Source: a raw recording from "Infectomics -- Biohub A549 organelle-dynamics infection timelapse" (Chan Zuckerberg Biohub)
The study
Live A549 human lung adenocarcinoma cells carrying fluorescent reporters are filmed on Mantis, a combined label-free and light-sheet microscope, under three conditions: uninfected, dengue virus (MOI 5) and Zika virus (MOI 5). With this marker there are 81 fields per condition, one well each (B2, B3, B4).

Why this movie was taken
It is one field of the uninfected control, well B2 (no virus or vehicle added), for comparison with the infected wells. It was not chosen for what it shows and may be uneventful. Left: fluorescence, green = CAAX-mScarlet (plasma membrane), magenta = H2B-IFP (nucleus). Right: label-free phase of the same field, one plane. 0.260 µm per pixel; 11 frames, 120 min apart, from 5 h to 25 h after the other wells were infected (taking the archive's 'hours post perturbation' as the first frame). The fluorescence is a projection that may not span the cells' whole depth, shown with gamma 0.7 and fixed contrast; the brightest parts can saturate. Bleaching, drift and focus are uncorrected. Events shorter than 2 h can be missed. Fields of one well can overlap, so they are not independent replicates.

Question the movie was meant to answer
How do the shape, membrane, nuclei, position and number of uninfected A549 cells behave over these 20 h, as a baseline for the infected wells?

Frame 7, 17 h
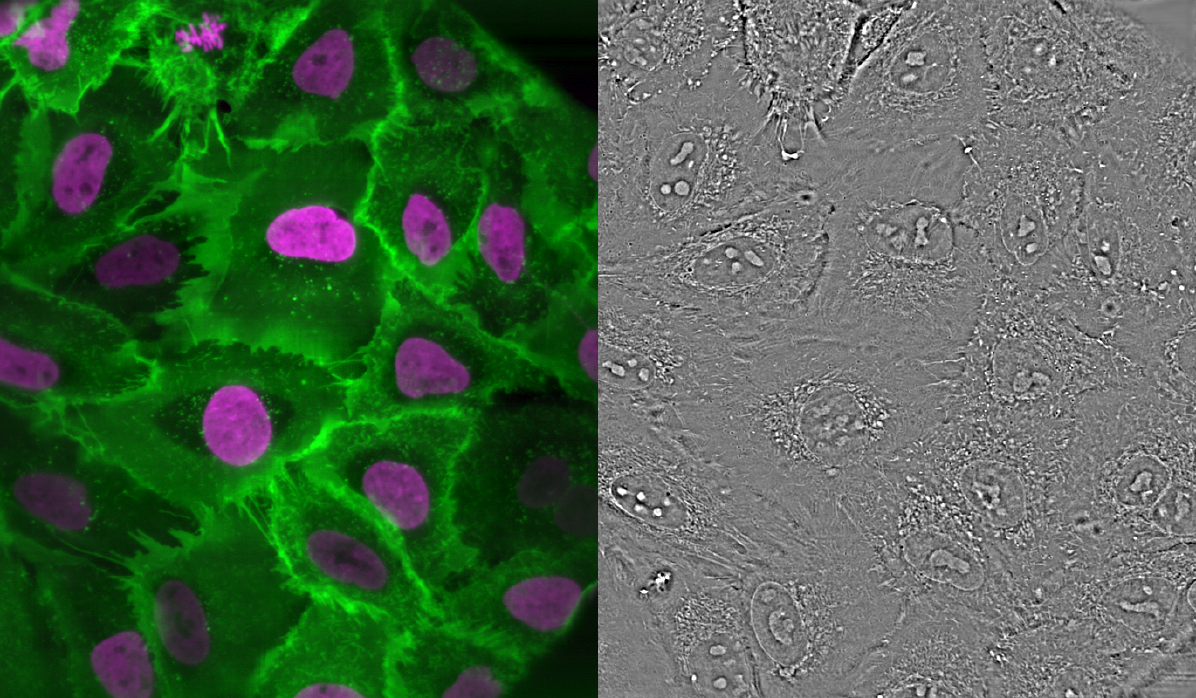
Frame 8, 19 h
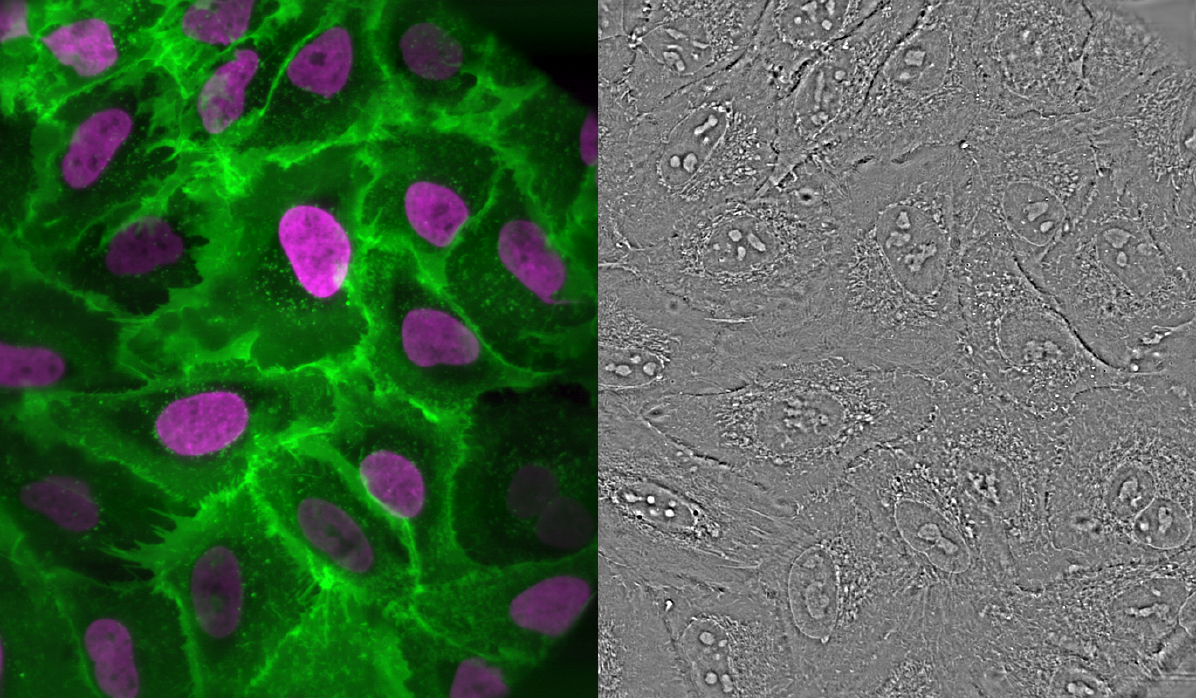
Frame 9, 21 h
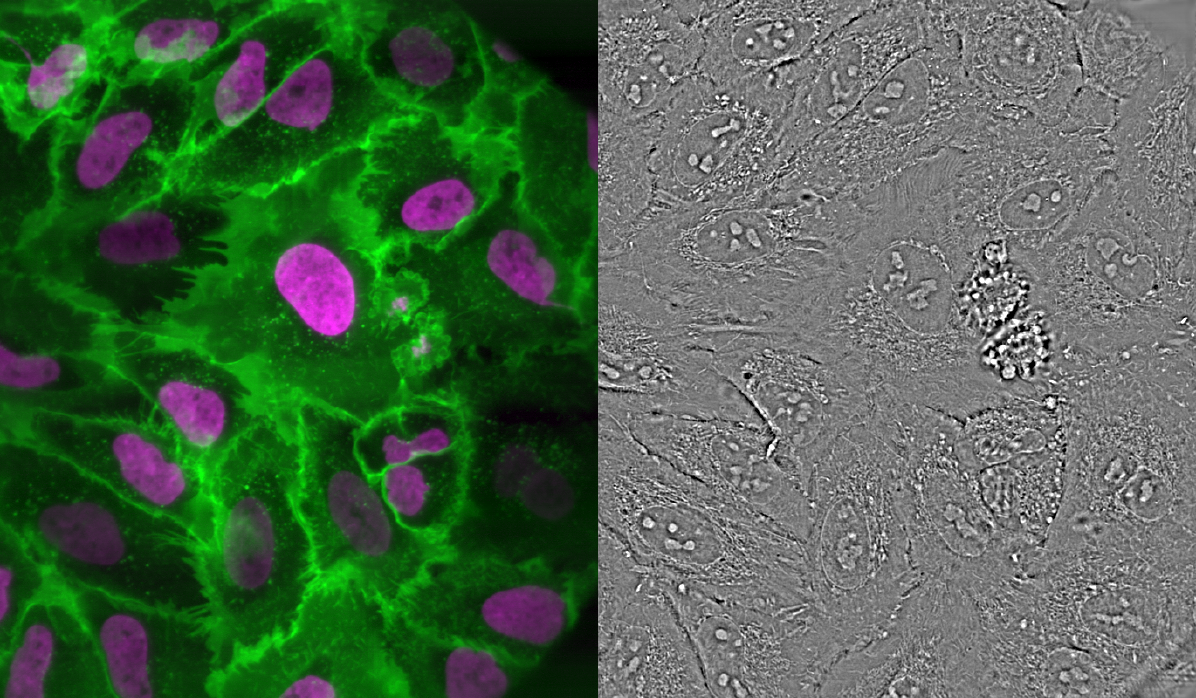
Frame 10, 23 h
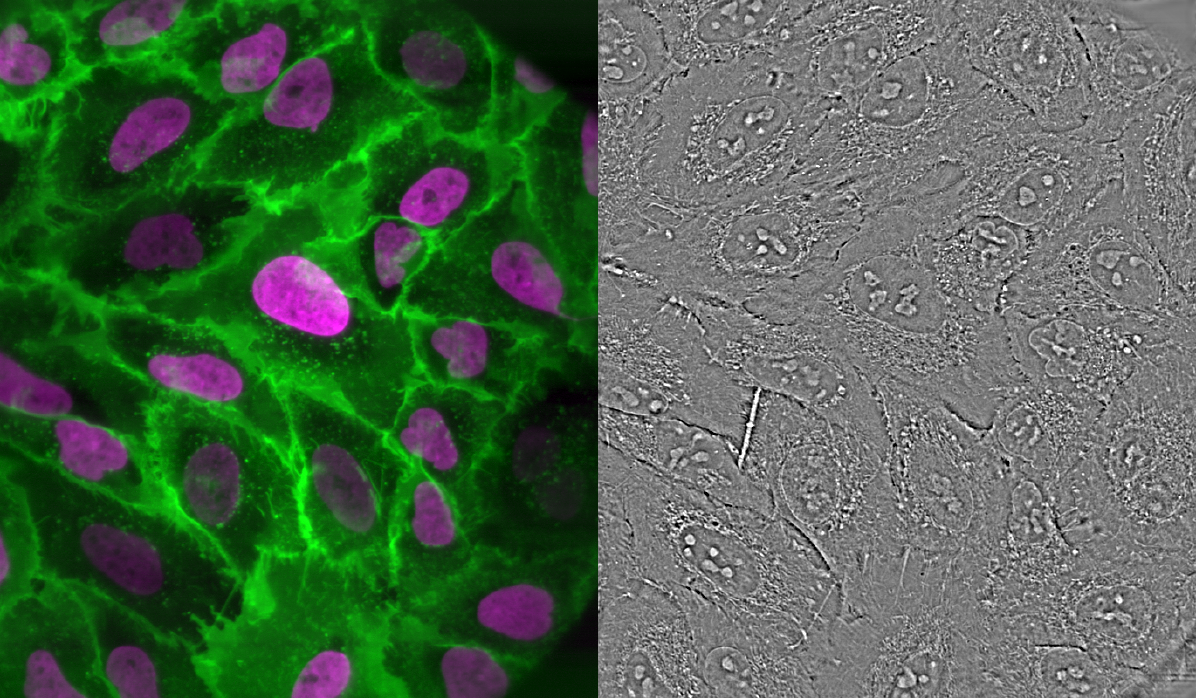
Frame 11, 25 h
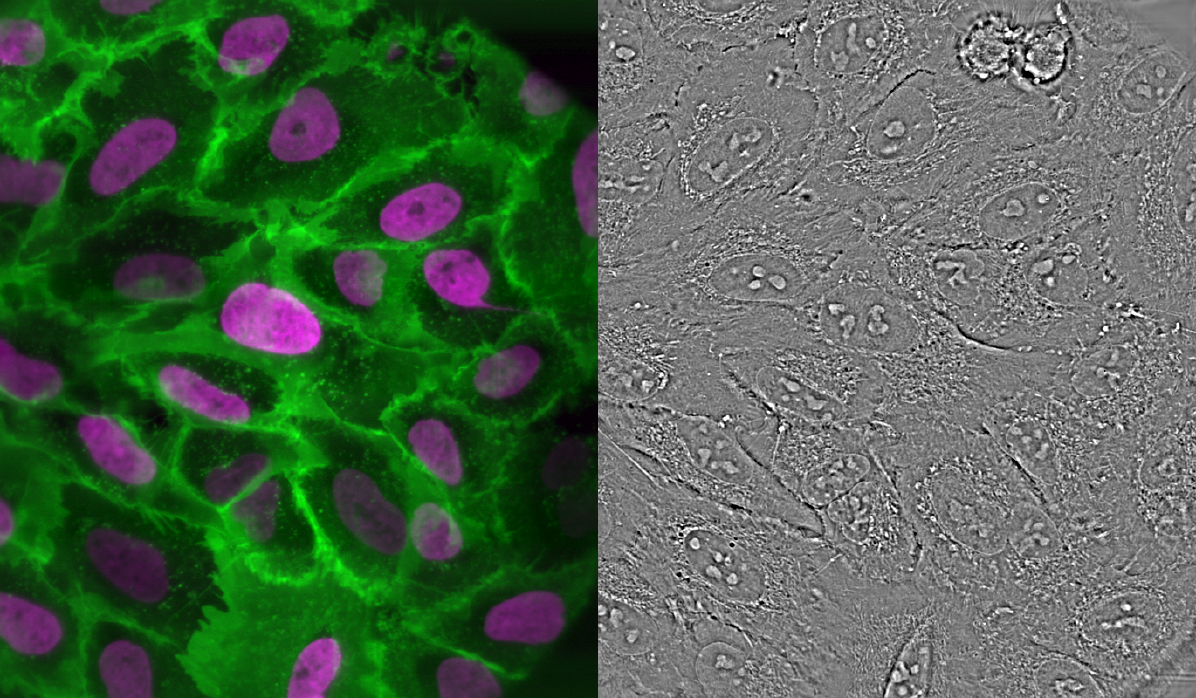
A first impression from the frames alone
Probable cytokinetic pairs look like dying cells and nearly lose their H2B in the projection. Seen: at 21 h a spread cell is replaced by two blebbed, phase-granular bodies with small H2B clumps totalling about a fifth of the parent's signal. By 23 h two flattened cells with nuclei and nucleoli flank the site. At 25 h another pair is rounded with little H2B or CAAX signal, but its phase outline is more ring-like and less granular, so the two events may not be the same stage or process. Inference: rounded daughters probably lie partly above the projected depth. If so, a fluorescence-only or granularity-based classifier would score divisions as death or cell loss, biasing comparison with infected wells. Death at 21 h followed by two neighbours moving in remains possible, and 25 h has no later frame.

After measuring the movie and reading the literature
Dividing cell blebs and briefly hides its chromatin
In uninfected lung cancer cells, one cell that seemed to break into two bubbling bodies with little DNA signal was very probably dividing normally: two hours later two flat cells with normal nuclei lay there and the DNA signal had returned, so the dip reflects how the image was made.

Two tests are missing: raw z-stacks, which would show where the chromatin lay, and a death reporter. Neither is available, so the cause of the H2B dip is inferred.

A549 cells round up to divide, bleb while the furrow closes, then flatten. The first reader proposed that a blebbed, chromatin-poor pair at 21 h was such a division, and that it could be mistaken for death.

Seen: one flat cell at 19 h is replaced at 21 h by two touching bodies, each rimmed by CAAX blebs, granular in phase, with one main H2B clump. At 23 h two flat cells with nucleoli lie there and persist at 25 h. Linking all nuclei leaves no newcomer unexplained. Integrated H2B runs 967, then 185, then 595 plus 608. Equal daughters and recovery make cytokinesis about 96% likely for this one event, although descent across a 2 h gap is inferred. Stable neighbours exclude bleaching or a focus step.

The dip recurs. In 4 of 4 rounded pairs that could be followed and measured, the pair held 0.04, 0.15, 0.15 and 0.38 of the later daughters' H2B. All are in one well with possibly overlapping fields. A fifth case has unequal later nuclei, two pairs were unresolved, and the 25 h pair (294 to 37) has no later frame. A neighbour already flat at 21 h showed no dip.

The projection could have produced the dip, in two ways. Depth truncation fits the dim clumps and the 3.4-fold difference between the 5 h sisters. But against it as sole cause, 3 of 3 measurable metaphase plates, bright and in view, also fell to 0.41-0.49, and the bright 5 h sister totals only about a fifth of its later nucleus. Compaction under a projection therefore contributes. I put truncation as the main cause at about 65%, lower than at first, and the first reader's specific cause is only partly supported.

The classifier claim is untested. Phase granularity does overlap with a dying dengue cell (0.26-0.29 against 0.25), yet only 1 strongly granular pair could be followed in 5 uninfected movies and no classifier was run. The clear death looks different as a whole: one shrunken, tailed body with bright chromatin and debris.

Blebbing in dividing cells is established; the nearest paper opened, PMC8065111, reports it mainly at anaphase poles. PMC13398926 notes the depth demands of rounded mitotic cells. What remains is a practical caution for this dataset: check the next frame and the full stack before scoring a chromatin-poor blebbed pair as dead.

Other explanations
1. Death at 21 h with two neighbours moving in: about 3%. For: blebs, granular phase, small clumps, 2 h gap. Against: no unexplained nuclei, equal daughters, no debris. The one clear dengue death (frames 8-11) is a single shrunken body with a tail, very bright chromatin (0.791 against 0.401) and persistent debris.
2. True chromatin loss: under 1%; recovery in 2 h to two equal nuclei is implausible.
3. Bleaching, gain or whole-field focus step: excluded by stable neighbours.
4. Compaction under the projection, without depth truncation, as main cause: about 30%. Metaphase plates in 3 of 3 measured cases fall to 0.41-0.49; it does not easily give 0.04-0.15 or dim, unequal sisters.
5. 25 h pair is dying: about 12%; cannot be tested.
6. Bias in scoring infected wells: untested. Phase granularity overlaps (21 h pair s.d. 0.26-0.29; dengue dying body 0.25; two dengue balls of unknown fate 0.27, 0.37), but no classifier was run and no error rate exists.

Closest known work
Nearest: PMC8065111 (opened, passages on blebs). Control dividing cells show more small dynamic blebs, mainly at the poles of anaphase cells, explained as relieving pressure imbalance. Same: blebs on cells completing division. Differs: control blebs are mainly polar; in the single case here they cover most of both daughters; A549, and H2B totals are not treated in those passages.
PMC13398926 RoundMi (opened in part): rounded mitotic cells needed 30-50 slices against 10-20 in interphase, and projection can cause artefacts. Same: depth problem. Differs: mitochondria, not histone.
PMC11205186 D-MAINS (opened in part): label-free mitosis, apoptosis and necrosis classes; mitosis defined as round with a bright border; multi-cell crops discarded. Differs: HeLa and Ovcar8; no granular cytokinetic pair in the passages read.
PMC4632591 (abstract only): blebbing occurs in mitosis.
Left as new: only measured dips for these A549 events, a dataset caution.

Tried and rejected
Newcomer cells: full-frame linking left no unexplained nuclei. Bleaching or focus step: neighbours stable. Phase s.d. as a death/division separator: fails, values overlap. Total H2B as separator: the one dengue death keeps 0.50 (418/833), metaphase plates 0.41-0.49, followed pairs 0.04-0.38; too few to use. Peak brightness as separator: fails, since metaphase plates (top pixels 0.52-0.77) approach the dying body (0.79).
Against or unresolved: 003003 gives a dip (205 -> 726) but unequal later nuclei (170, 556), so sisterhood is unsure. In 000007, the frame 9 pair (776) merges with neighbours in frame 10 (1993), so its ratio is not usable, and a rounded pair at x90 y300 in frame 8 shows no separate H2B and was not followed with confidence. The second later daughter in 007008 merges with a neighbour on thresholding, so its 640 rests on a circular aperture. The plates in 007008 frame 7, 002005 frame 7 and main frames 1 and 7 could not be matched cleanly to separate daughters, so they were not counted. For pairs other than main 21 h the parent was not measured; daughters were the denominator.

